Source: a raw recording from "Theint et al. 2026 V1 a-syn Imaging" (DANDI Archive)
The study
The authors inject primary visual cortex (V1) of Thy1-jRGECO1a mice with alpha-synuclein pre-formed fibrils, which seed aggregates, or a control solution. They image the awake mice through a cranial window over the following months, as a model related to Lewy body dementia.

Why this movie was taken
It is one of many sessions, with spontaneous activity or gratings, collected to compare neuronal activity. This is mouse 698, awake and head-fixed, 2 months after injection; the file does not say which injection it got. Upper layers of V1 are shown. jRGECO1a is a red calcium indicator that brightens when neurons and their processes fire; it does not report aggregates. Left: fluorescence. Right: the same field as dF/F against each pixel's 30th percentile, black 0% to white +101%; faint flickering grain is photon noise. By protocol, gratings drifting in one of 8 directions appear for 1 s with 3 s of gray between; onset times and directions are not in the file. Excerpt of 59.6 s, 150 frames, each averaging 4 raw frames (0.4 s), so fast events are blurred. Lateral motion was aligned; motion in depth and bleaching were not corrected. Pixels 1.1 µm; orientation may be rotated or mirrored.

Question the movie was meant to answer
Which cells in this field change in fluorescence while gratings are shown, when, and how strongly?

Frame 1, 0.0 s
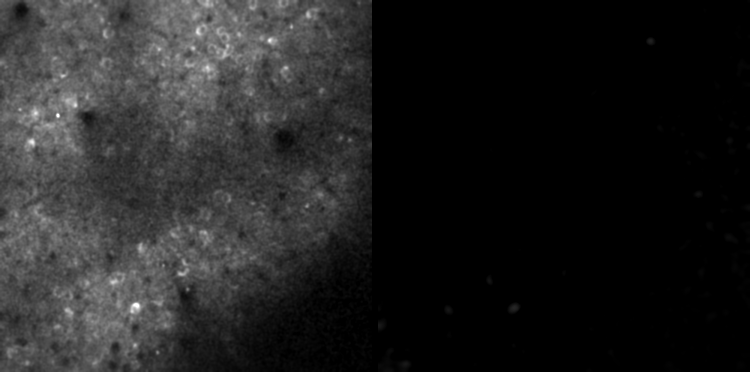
Pyramidal neurons in the upper layers of V1 sit here in a dense felt of dendrites and axons, and jRGECO1a reports their firing: action potentials open voltage-gated calcium channels, calcium binds the indicator, and fluorescence rises quickly, then falls as calcium is cleared. In Thy1-jRGECO1a mice the signal halves about 0.11-0.18 s after a visual response, as measured under anesthesia (PMC6181368), so a burst can be gone within one or two of these 0.4 s frames. Many somata appear as rings because the indicator fills the cytoplasm and is largely kept out of the nucleus, while the diffuse glow between them is neuropil. The round dark gaps are probably blood vessels, and the large dark region at one corner may lie under a surface vessel or the window edge; activity there is poorly measured. A few compact bright spots could be indicator held in lysosomes, as is known for jRGECO1a, so resting brightness alone does not mean firing.

In mouse V1, many neurons respond selectively to grating direction, and running or arousal scales those responses. The session asks which cells are recruited, and whether seeded alpha-synuclein alters that, though this mouse's injection is unknown.

For now the network is mostly quiet. Only a few somata stand slightly above their own baseline in dF/F, the clearest being the bright cell in the close-up, with two weaker neighbours and another far across the field. They may be firing sparsely or decaying from earlier activity; one frame cannot tell.

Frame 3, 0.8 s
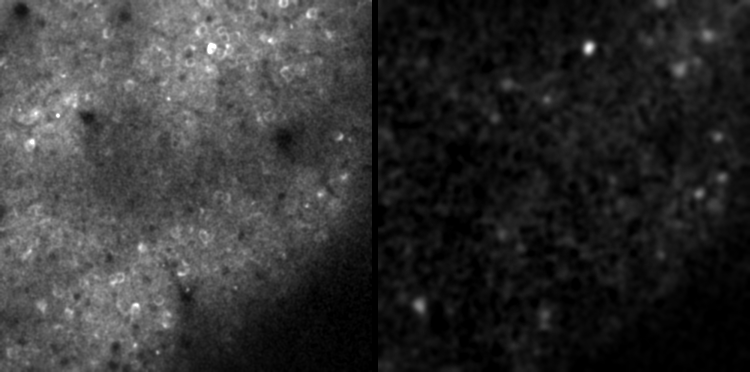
A sparse set of neurons starts firing within 0.4 s, and each follows its own course. One soma in the cluster of ring-shaped cells brightens by 0.4 s and climbs further by 0.8 s to near the top of the dF/F scale, its ring now filled by glare. This probably reflects a burst adding calcium faster than it is cleared. A cell on the far side of the field peaks by 0.4 s and is already fading. Two somata near the dark corner also rise early, while others nearby join or strengthen by 0.8 s.

The neuropil lifts with them: mean fluorescence across the field rises by about 18% from the first frame to 0.4 s. Nuclei and vessel lumens stay equally sharp, so a change of depth is not needed, and more neurites firing is the simpler reading.

No step of light from the stimulus screen reaches the tissue-poor dark corner, so the screen is probably gray. This scattered firing is therefore more likely spontaneous or linked to behavioural state than driven by a grating. The bright cell elevated at the start returns to baseline, supporting decay.

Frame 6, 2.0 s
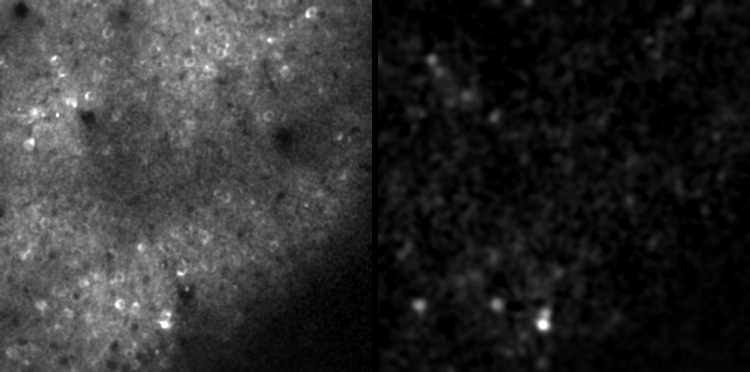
Activity passes from one sparse set of neurons to another rather than rising across the network. The strongly firing ring-shaped soma dims by 1.2 s and is near baseline by 1.6 s, as expected if its burst stopped and calcium was cleared. Two neurons beside that cluster follow in turn, one strongest at 1.2 s and its neighbour at 1.6 s. Near the dark corner, one soma drops out by 1.2 s while another lasts until 1.6 s; both are quiet by 2.0 s. On the opposite side, a soma beside a probable vessel brightens at 1.6 s and strengthens by 2.0 s, joined by an adjacent cell and another farther away.

The far-side cell that was fading at 0.8 s dims again at 1.2 s and then brightens to near the top of the scale at 1.6 s, probably from renewed spiking.

The dark corner still receives no clear step of screen light, so this staggered recruitment probably unfolds under the gray screen. Spontaneous firing passing between small groups of cells fits better than a grating crossing successive receptive fields, although a late response to an earlier stimulus cannot be excluded.

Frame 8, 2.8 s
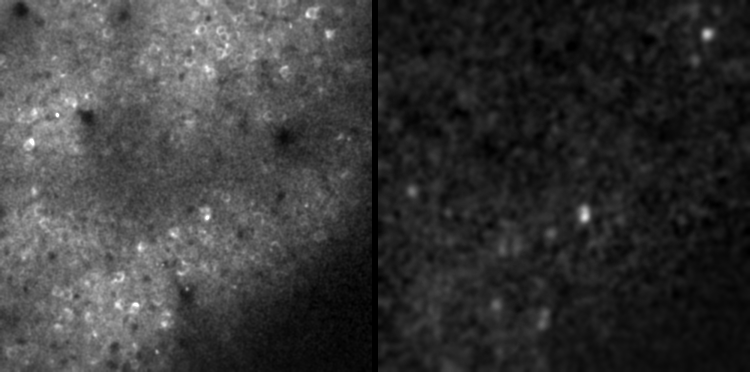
A grating probably appears now, and the active set of neurons turns over with it. The dark corner, which holds almost no labelled tissue, brightens at 2.4 s and more at 2.8 s; this is best explained as stray light from the stimulus screen, and it marks when the stimulus is on.

At 2.4 s one neuron between the vessel-side pair and the outer active soma climbs from moderate to near the top of the dF/F scale, suggesting added spikes. The vessel-side pair stays bright, a fainter soma joins, and the outer soma and the weak chain across the field fade.

At 2.8 s those strongly active cells drop together to weak residuals, while a compact two-lobed source, perhaps two touching somata, appears mid-field at about 80% dF/F and another cell appears far away. Falls of this size within 0.4 s fit the fast decay of jRGECO1a in these mice once bursts end. The same nuclei, rings and vessel outlines remain in place, so a shift in depth is not supported. The diffuse lift is part screen light, spread over the whole field, and part extra neuropil fluorescence on the side with the bright tissue near the vessel, where grating-driven axons and dendrites could be firing.

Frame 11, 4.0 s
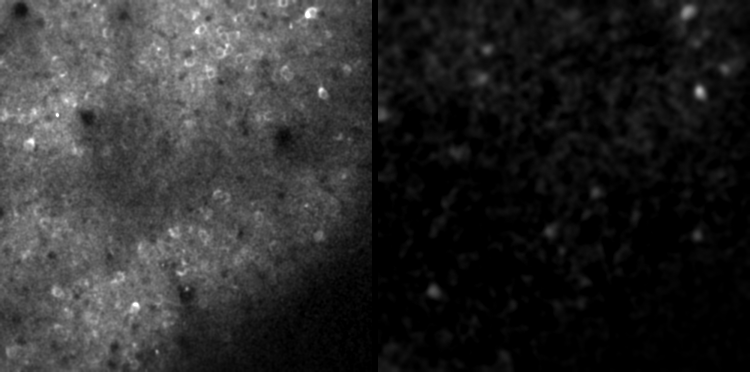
The active neurons change over almost completely within 1.2 s as the grating ends and the screen returns to gray. The two-lobed source stays bright through 3.2 s, then falls to a weak residual at 3.6 s, just after the screen light in the dark corner goes off, so it behaves like a cell pair driven by the grating. A soma beside it climbs stepwise to a peak at 3.6 s and drops to a weak residual at 4.0 s; it may be responding late or firing on its own. Two somata above the mid-field brighten only at 3.6 s, and the far cell bright since 2.8 s fades at 4.0 s as others light up around it.

Losses this large in 0.4 s are within reach of jRGECO1a in Thy1 mice, whose signal halves in under 0.2 s (PMC6181368). The same rings, nuclei and vessel edges persist from 2.4 to 4.0 s, with the rings of silent cells easier to see as firing stops, so real starts and stops of firing explain the turnover.

One dim soma on the opposite side stays raised at 3.6 and 4.0 s. The diffuse lift is already mostly gone at 3.6 s, as expected if it came from screen light and stimulus-driven neuropil.

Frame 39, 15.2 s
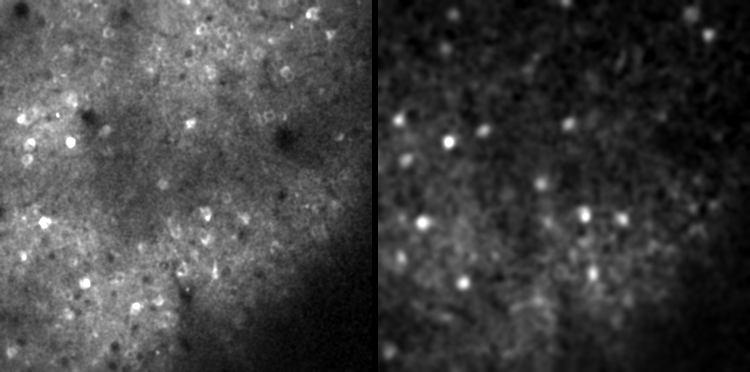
The network goes through two gratings and a lull, then enters the broadest recruitment so far. The grating at 6.4-7.2 s drives one soma on the tissue side of the dark-corner vessel close to the top of the dF/F scale and the two-lobed mid-field source to about half of it; at the next, near 10.8 s, both respond little, as direction-selective cells might.

Nearly all neurons and neuropil fall to or below baseline at 12.0 s. Neuropil then lifts from 12.4-12.8 s, and by 13.2 s somata are active on the vessel side, mid-field and in a chain along the dark corner. Screen light reaches the corner only at 14.4 s, so this bout begins more than a second before the grating and the visual response is laid on top of it.

The members keep changing: the two-lobed source is raised in every frame from 13.2 to 15.2 s, suggesting continued spiking, while most of the chain fades. A neighbour of it is clipped from 14.0 to 14.8 s and falls by about half at 15.2 s, just as others peak; that fall is not too fast for calcium clearance.

Nuclei and vessels stay about as sharp as before, which argues against a large depth shift. Widespread firing with raised neuropil that starts ahead of the stimulus fits arousal or running, though neither is recorded here.

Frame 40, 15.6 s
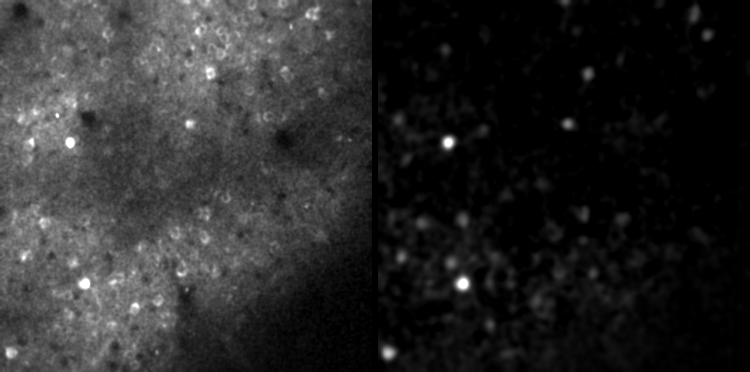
The broad recruitment collapses within 0.4 s, leaving a few neurons strongly active. Neuropil drops to or below baseline across the field, and several near-maximal somata, including the mid-field two-lobed source and the one along the dark corner, shrink to weak residuals. The screen light in the dark corner has also gone, so the end of the grating and the end of the wider bout fall together. Calcium clearance can account for the speed, because in Thy1-jRGECO1a mice the signal halves in less than 0.2 s after a visual response (PMC6181368). Nuclear-excluded rings look crisper mainly because the neuropil around them has dimmed; nuclei and vessels keep their place and contrast.

Two neurons stand out against this loss. The soma beside the vessel stays at the top of the dF/F scale, and another farther from it holds or strengthens, though clipping hides its true size. Staying bright while their surroundings fall makes them the more convincing sustained responders, probably still spiking. A soma at the edge of the field and another beyond mid-field brighten only now, which suggests late or spontaneous firing.

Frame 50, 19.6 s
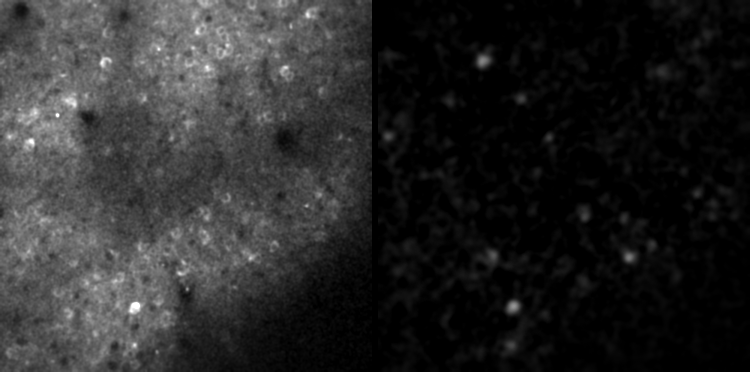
The network falls nearly silent, then recruits a largely different set of neurons, first spontaneously and then with a grating. The two strong somata left at 15.6 s drop by more than half at 16.0 s and are almost lost by 16.4 s, as bursts that have ended should be. By 16.8 s nearly every cell and the neuropil sit at or below baseline.

By 17.6 s neuropil lifts and scattered somata brighten, mainly on the far side and along the dark corner. No screen light reaches the corner yet, so this rise precedes the grating and is probably spontaneous or state-related. The light step comes at 18.4 s and peaks at 18.8 s, and activity then shifts toward the dark corner as far-side cells fade.

One soma on the tissue side of the dark-corner vessel brightens with it from 18.4 to 18.8 s, reaches about 60% dF/F and remains raised at 19.6 s while neuropil subsides, and its outline stays visible throughout. A cell along the dark corner follows the same course and is strongest at 19.2 s, and the two-lobed mid-field source rises at 18.8 s. These three are probably driven by the grating. A neighbour of the tissue-side soma loses its signal by 19.6 s, and another soma on the vessel side is raised then.

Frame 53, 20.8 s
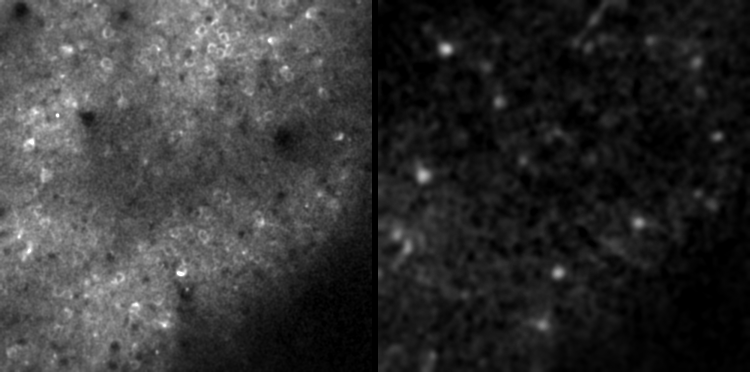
The network briefly falls quiet, then recruits a new sparse set of neurons under the gray screen. By 20.0 s nearly all somata and neuropil sit at or below baseline, leaving one clear far-side cell that is lost at 20.4 s and a weaker one at the field edge.

The soma beside the probable vessel at the dark corner brightens at 20.4 s and holds or strengthens at 20.8 s. Its outline was already visible while dim, so real spiking is the likely cause. On the opposite side, another soma rises over the same two frames, while others last only one, as single short bursts would at this frame time.

At 20.8 s neuropil lifts and thin processes appear, one isolated and others beside somata. Spikes travelling back into dendrites could open calcium channels there, or these neurites may carry local or axonal activity. No screen light reaches the dark corner during this lift, which comes about 2 s after the last grating, so it is probably spontaneous or state-related rather than stimulus-locked. The tissue-side soma raised at 19.6 s has meanwhile returned to baseline, consistent with the end of its response.

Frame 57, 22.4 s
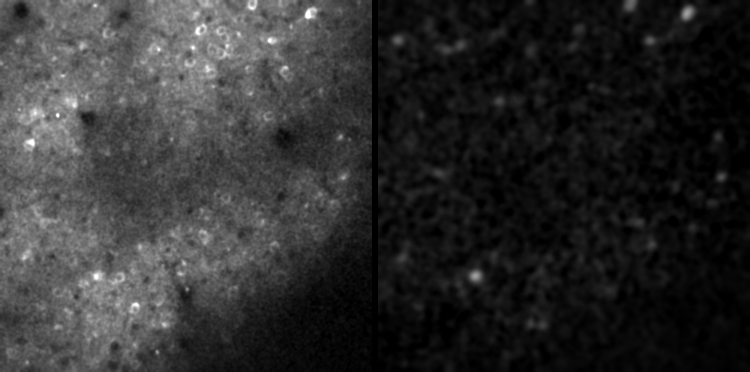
The neurons recruited at 20.8 s fade at different rates, and the network then falls quiet again with only a few cells active. The opposite-side soma dims stepwise through 21.2 and 21.6 s and is nearly lost by 22.0 s; in these mice jRGECO1a falls faster than that after firing stops, so a dwindling spike train probably stretches the tail. Near the dark corner, the soma below the vessel-side cell strengthens at 21.2 s and is joined by a touching neighbour at 21.6 s. A cell at the tissue edge lights up at 21.2 s, with a weak rise at 20.8 s, and stays bright at 21.6 s. All three drop to weak residuals at 22.0 s as neuropil falls, a shared end to firing under the gray screen.

The vessel-side soma nearly loses its signal at 21.2 s and weakly regains it at 21.6 s, which could be two separate bursts. Rings and vessels keep their outlines throughout, so these are more likely changes in firing than in focus.

By 22.4 s one soma has risen over two frames, and a far-side cell that dimmed at 22.0 s brightens again, perhaps from renewed spiking. The dark corner only begins to brighten in this frame, so the next grating is just starting.

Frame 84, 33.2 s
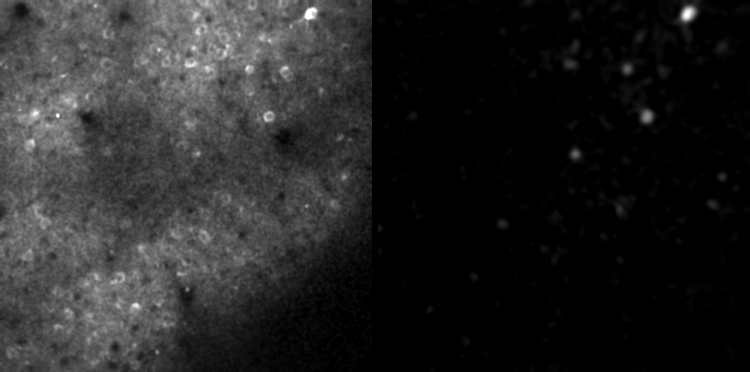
Gratings near 26.8 and 30.8 s each recruit a soma on the tissue side of the dark-corner vessel, and other neurons fire in succession between them. At 26.4-27.2 s that soma brightens with the screen light in the dark corner and clips the +101% dF/F ceiling, then returns to baseline by about 28.4 s as the network falls into a lull.

At 30.4 s, as the next grating begins, one soma near a vessel flares almost to the top of the dF/F scale, then dims to moderate at 30.8 s and nearly vanishes at 31.2 s, as a short burst followed by calcium clearance should. The tissue-side soma brightens at 30.8 s with a neuropil lift, holds about 60% at 31.2 s, weakens at 31.6 s and is near baseline by 32.0 s. Its outline stays visible before and after, making it one of the most convincing cases of real firing. The lift at 30.8 s coincides with the screen-light step, 4 s after the one at 26.8 s, so this response is probably visual.

By 33.2 s, in the gray period, neuropil falls below baseline across the field, yet the far-side cell active at 22.4 s returns near maximum. Two ring-shaped somata also strengthen from weak signals at 32.8 s. These cells probably fire without a grating.

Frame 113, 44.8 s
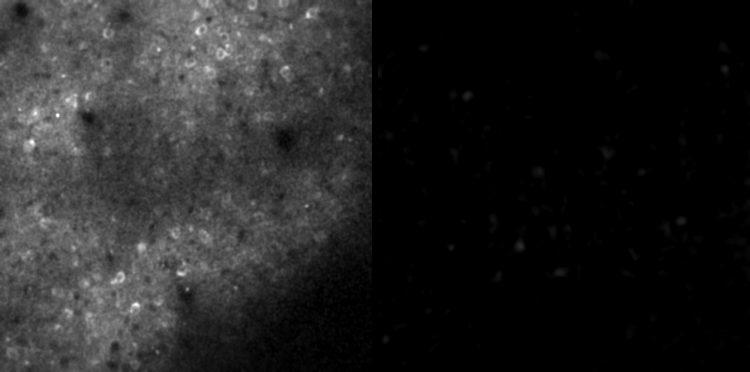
Gratings near 34.8, 38.8 and 42.8 s recruit different neurons, with lulls and brief spontaneous firing between them. At 38.8-39.2 s the soma on the tissue side of the dark-corner vessel again clips the dF/F ceiling, but it barely changes at 34.8 and 42.8 s, as expected of a direction-selective cell. At 42.8 s a soma near the other vessel flares instead.

Neurons and neuropil are near or below baseline at 41.2 s and again at 44.8 s. At 42.4 s a soma near the dark corner brightens, strengthens with a touching neighbour at 42.8 s as the grating lifts the neuropil, and is almost lost by 43.2 s. Another nearby is strong at 44.0 s, leaves a weak residual at 44.4 s and is gone by 44.8 s. Its ring is visible at both 33.2 and 44.8 s, so a short burst is the likely cause.

The far-side cell stays visible but dimmer, so it probably stopped firing. The two rings active at 33.2 s also sink toward the neuropil, as inactive cells do.

The field-wide lift at 42.8 s comes with screen light in the dark corner and fits a grating. The lift at 44.0 s comes without it, about 1 s after the grating, so it is probably spontaneous or state-related.

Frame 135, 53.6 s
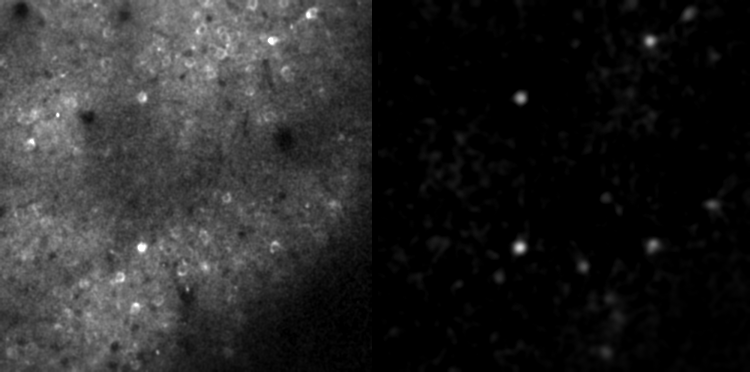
Two gratings drive brief broad lifts, and between them a few neurons fire strongly under the gray screen. Near 46.8 s the soma on the tissue side of the dark-corner vessel clips the dF/F ceiling, and a mid-field soma reaches about 80%. At 50.8 s neuropil lifts across the field with the screen light and the tissue-side soma reaches about 85%; the lift is fading by 51.2 s and gone by 52.0 s, as it should when a 1 s stimulus ends.

Two somata on the side opposite the dark corner stay active after it. One, raised from 50.8 s, nearly drops out at 52.0 s, flares to about 85% at 52.4 s, dims at 52.8 s and is moderate at 53.2 and 53.6 s, which suggests repeated bursts. The other rises at 51.6 s, dims to near baseline at 52.4 s and strengthens through 53.6 s. A third soma, near the corner-side vessel, is at baseline at 52.8 s, flares at 53.2 s and is stronger at 53.6 s. It was already visible while dim at 44.8 s and neuropil stays low around it, making it a strong candidate for a real burst. Another soma beside the dark corner is raised at 51.2 s, lost at 52.0 s and bright again by 53.2 s.

No screen light is present from 52.0 to 53.6 s, so this later firing is probably spontaneous or a delayed effect of the grating.

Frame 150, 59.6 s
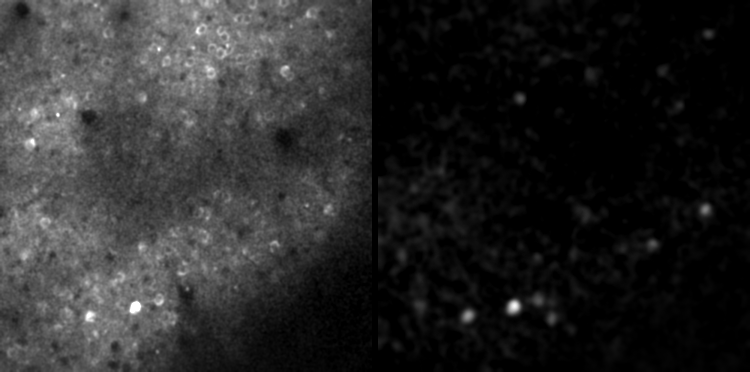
The network passes through two bouts of recruitment exactly one grating cycle apart, separated by a near-complete lull. Neuropil and many somata lift at 54.4 s as screen light reaches the dark corner, and the lift outlasts the 1 s grating, fading through 56.0 s and gone by 56.4 s. An elongated mid-field source, perhaps two touching cells, rises from 54.8 s, clips at 56.0 s, then falls through 56.4 and 56.8 s to near baseline by 57.2-57.6 s, even though its surroundings have already collapsed. That tail is longer than jRGECO1a's decay in these mice, so the source probably keeps spiking for a while after the grating.

The second lift arrives at 58.4 s, peaks at 58.8 s and is fading at 59.2 s, again with screen light. The corner-side soma that flared at 53.6 s is strong at 54.4 s, weaker at 56.0 s, strong again at 58.4 s and near baseline by 59.2 s, so it probably fires repeatedly. A soma near it rises at 58.4 s, clips at 58.8-59.2 s and stays bright at 59.6 s as neuropil subsides; a neighbour joins it at 59.2 s, probably through a separate burst.

The two lifts start 4 s apart, on the grating rhythm, so a visual drive is likely for both. The length of the first suggests that arousal or spontaneous activity added to it.

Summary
Upper-layer V1 neurons report firing as calcium enters during spikes and binds jRGECO1a; in Thy1-jRGECO1a mice the signal then halves in about 0.11-0.18 s (PMC6181368). Small, changing sets of cells fire against a mostly quiet network. The broadest recruitment comes at 13.2-15.2 s, starting over a second before a grating, and at 54.4-56.0 s, starting with one.

The gratings can be timed from the movie. The tissue-poor dark corner brightens by a nearly constant amount every 4.0 s, near 2.8, 6.8, 10.8 s and so on to 58.8 s, fifteen times. The step is about as large in the dimmest areas whatever the neurons are doing, and it is missing from a black-screen session of the same mouse, so it is probably stray screen light. After that light is removed, neuropil in the bright tissue on the vessel side still rises by about 13%, while neuropil in the cluster of ring-shaped cells does not. That patch probably represents the stimulated part of the visual field.

Field-wide lifts near 8.8, 13.2, 17.6-18.0, 20.8 and 44.0 s come without screen light and are probably spontaneous or linked to behavioural state. Nuclei and vessels keep their contrast within about 10% throughout, so depth motion does not explain the abrupt changes.

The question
Largely answered for timing. Of 186 spots that brighten at some time, 29 rise with the gratings and 7 or 8 fall (5% false discovery rate); the same test finds none in the black-screen session. The most regular responder is the two-lobed mid-field source, which rises at 13 of 15 gratings, usually by 30-80% dF/F and to the ceiling near 15 and 56 s. A soma beside the dark corner rises at 12. The soma on the tissue side of the corner vessel is the most selective: it reaches or nearly reaches the +101% ceiling near 7, 27, 39, 47 and 59 s, about 85% near 51 s, 60% near 19 and 31 s, 40% near 15 s, and 20% or less, much of it screen light, near 3, 11, 23, 35, 43 and 55 s. Three other somata respond to about half the gratings.

Clipping hides the largest amplitudes, and without directions tuning cannot be measured. The movie cannot show an alpha-synuclein effect, because the injection is unknown and there is no comparison.

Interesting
1. The tissue-side soma's response pattern nearly repeats after 32 s, the time eight directions would take at 4 s each. A fixed order and direction tuning are possible, but confidence is low: the pattern repeats about as well after 20 s, and the two-lobed source does not repeat after 32 s. Stimulus logs would test it.

2. The neuropil response is confined to part of the field. In other V1 recordings neuropil follows gratings more reliably than neighbouring somata do (PMC5519560). Retinotopy is my guess for the boundary; moving the stimulus on the screen should move the patch. A shuttered-laser control would confirm the stray light.

3. Some cells do the opposite. A cell at the tissue edge fires near 0.4-1.6, 4.4-6.0, 17.6, 21.4, 25.6, 45.6 and 49.6 s, always between gratings, and is quiet during nearly all of them; the far-side cell is also most active in the gray periods. Suppression by the grating, a delayed response to its offset or spontaneous firing could explain this. Gray-only recordings of the same cells would separate these.

